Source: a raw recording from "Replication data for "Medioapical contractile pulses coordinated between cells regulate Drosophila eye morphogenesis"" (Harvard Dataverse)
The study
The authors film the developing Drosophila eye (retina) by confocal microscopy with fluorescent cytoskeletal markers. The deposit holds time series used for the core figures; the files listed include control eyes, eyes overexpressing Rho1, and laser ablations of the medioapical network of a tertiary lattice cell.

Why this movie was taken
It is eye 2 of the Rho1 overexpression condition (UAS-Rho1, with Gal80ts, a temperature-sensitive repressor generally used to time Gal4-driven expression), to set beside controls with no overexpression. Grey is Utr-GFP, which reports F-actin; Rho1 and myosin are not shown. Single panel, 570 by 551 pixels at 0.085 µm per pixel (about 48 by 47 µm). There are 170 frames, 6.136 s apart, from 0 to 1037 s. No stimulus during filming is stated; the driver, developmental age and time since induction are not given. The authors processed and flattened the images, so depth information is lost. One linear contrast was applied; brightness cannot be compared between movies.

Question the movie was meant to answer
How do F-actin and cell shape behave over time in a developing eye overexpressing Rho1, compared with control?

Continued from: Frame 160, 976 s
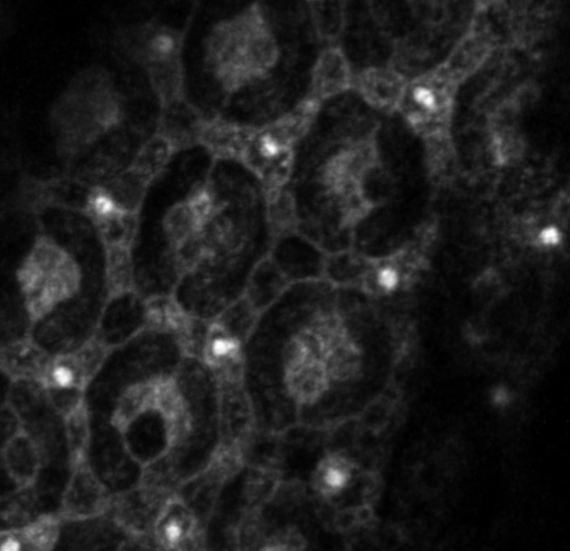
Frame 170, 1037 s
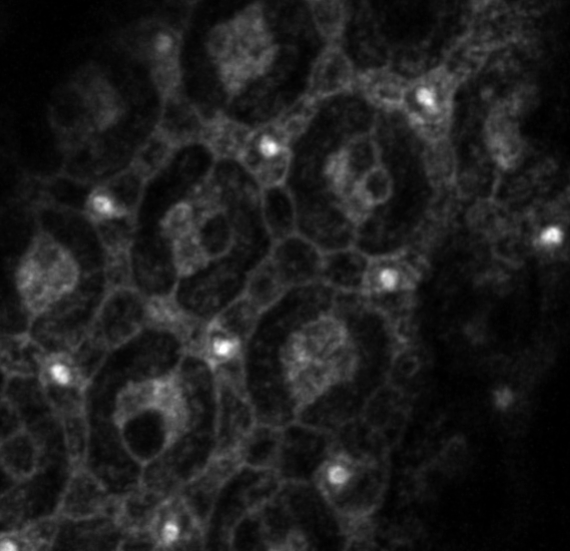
Cone cells are still changing state at the end of the movie. In the left-of-centre ommatidium, one cone cell clears from about 1006 s into a ringed pocket by 1019 s. Its neighbour goes from thin mesh to a dense, straight-edged strip, so release and assembly happen side by side. Beside the upper-right bristle, the cone notch becomes a smaller, ringed apex as the adjoining cell thins. The central lobes merge again, while the large lower-left pocket persists.

Between the left-of-centre and upper-right ommatidia, a mesh-filled lattice cell becomes an actin-poor lens by 1019 s, as the open triangle touching it regains sparse mesh. The dark polygon left of the left-hand central bristle also regains mesh yet stays broad, so assembly again appears to precede any shrinkage. Outlines sharpening near the lower bristle may be focal.

Overall, F-actin cycles locally and reversibly despite excess Rho1. Whether Rho1 alters its amplitude, duration or the shape response needs the control.

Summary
The apical retina is a mechanically coupled epithelium. Cone and lattice cells build and lose medioapical F-actin meshwork while junctional F-actin continues to outline them; primary pigment cells stay comparatively actin-poor. In known pathways, Rho1 promotes actin assembly through Diaphanous and contractility through Rok and myosin II. In pupal cone cells, losing myosin activity enlarges the apex and activating myosin shrinks it [PMC5443664].

Cone and lattice cells changed state individually for the whole 1037 s, while the ommatidial layout persisted. The lower-left cone cluster had two ringed pockets by 184 s, refilled by 344 s, opened a different pocket at about 509–720 s, and had another large one from about 828 s to the end. In the left-of-centre cluster, the left cone cell stayed actin-poor from about 120 to 890 s while the upper cell opened by 288 s and was largely refilled by 675 s, and the lower-right cell was open only from about 368 to 497 s. One lattice cell lost its mesh from about 258 s, rounded and grew from about 13 to 18 µm² by 344 s, and shrank to about 6 µm² by 687 s as mesh returned. Touching lattice cells sometimes changed oppositely, as beside the left-hand central bristle (798–951 s). Fading along the right side was largely focal.

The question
The movie answers this partly. Under Rho1 overexpression, medioapical F-actin cycles locally, mostly reversibly and out of step between cells. Low-actin states last from about a minute to more than twelve. Some cells open or round as mesh disappears and become smaller or more angular when it returns (lattice cell at 344 and 724 s; cone clusters at 546 and 675 s), but actin can return without obvious shrinkage (239 and 1037 s). Excess Rho1 therefore does not lock these cells into permanent actin accumulation or contraction.

Against the one control eye examined, cone clusters are the clearest difference: control clusters stay mesh-filled for 889 s with only shallow gaps, whereas deep pockets recur here and in another Rho1 eye. Sampling the middle of each cluster over time, a deep pocket was present in about 36% and 20% of samples in the two Rho1 eyes and 2% in the control. This does not establish that Rho1 causes them. The ablation eyes, not labelled as Rho1 overexpression, also show cone pockets before the laser fires, so age or genotype could matter. Lattice pulse size and duration were not compared with control, and Rho1 level, myosin and tension are unseen.

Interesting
1. Cone cells in one cluster cycle independently (393, 675 and 1037 s), suggesting cell-level control of contractility. I am confident of the actin asynchrony, less so of its cause. Mosaic Rho1 expression with Rho-activity and myosin reporters, beside age-matched controls, would test it.

2. Emptied apices often round up inside an intact junctional ring (lattice cell at 393 s; lower-left cone at 1037 s). In one of the dataset's ablation eyes, destroying a tertiary cell's medioapical network makes its apex empty, round and grow from about 11 to 18 µm² in 90 s, matching the size and look of the naturally emptied lattice cell here. Loss of the mesh's inward pull is thus a plausible cause, with neighbour tension or internal pressure opening the apex; doming, projection or laser damage could contribute. Unflattened z-stacks with a membrane marker, plus myosin imaging as a cell empties, would test it.

3. Touching lattice cells can exchange actin states (798 to 933–951 s). Contraction may stretch a neighbour, or the cells may cycle independently and coincide. I am moderately sure of these examples, unsure of coupling. Cross-correlating area and actin across many pairs, then ablating one cell's network and watching its neighbour, would separate these.

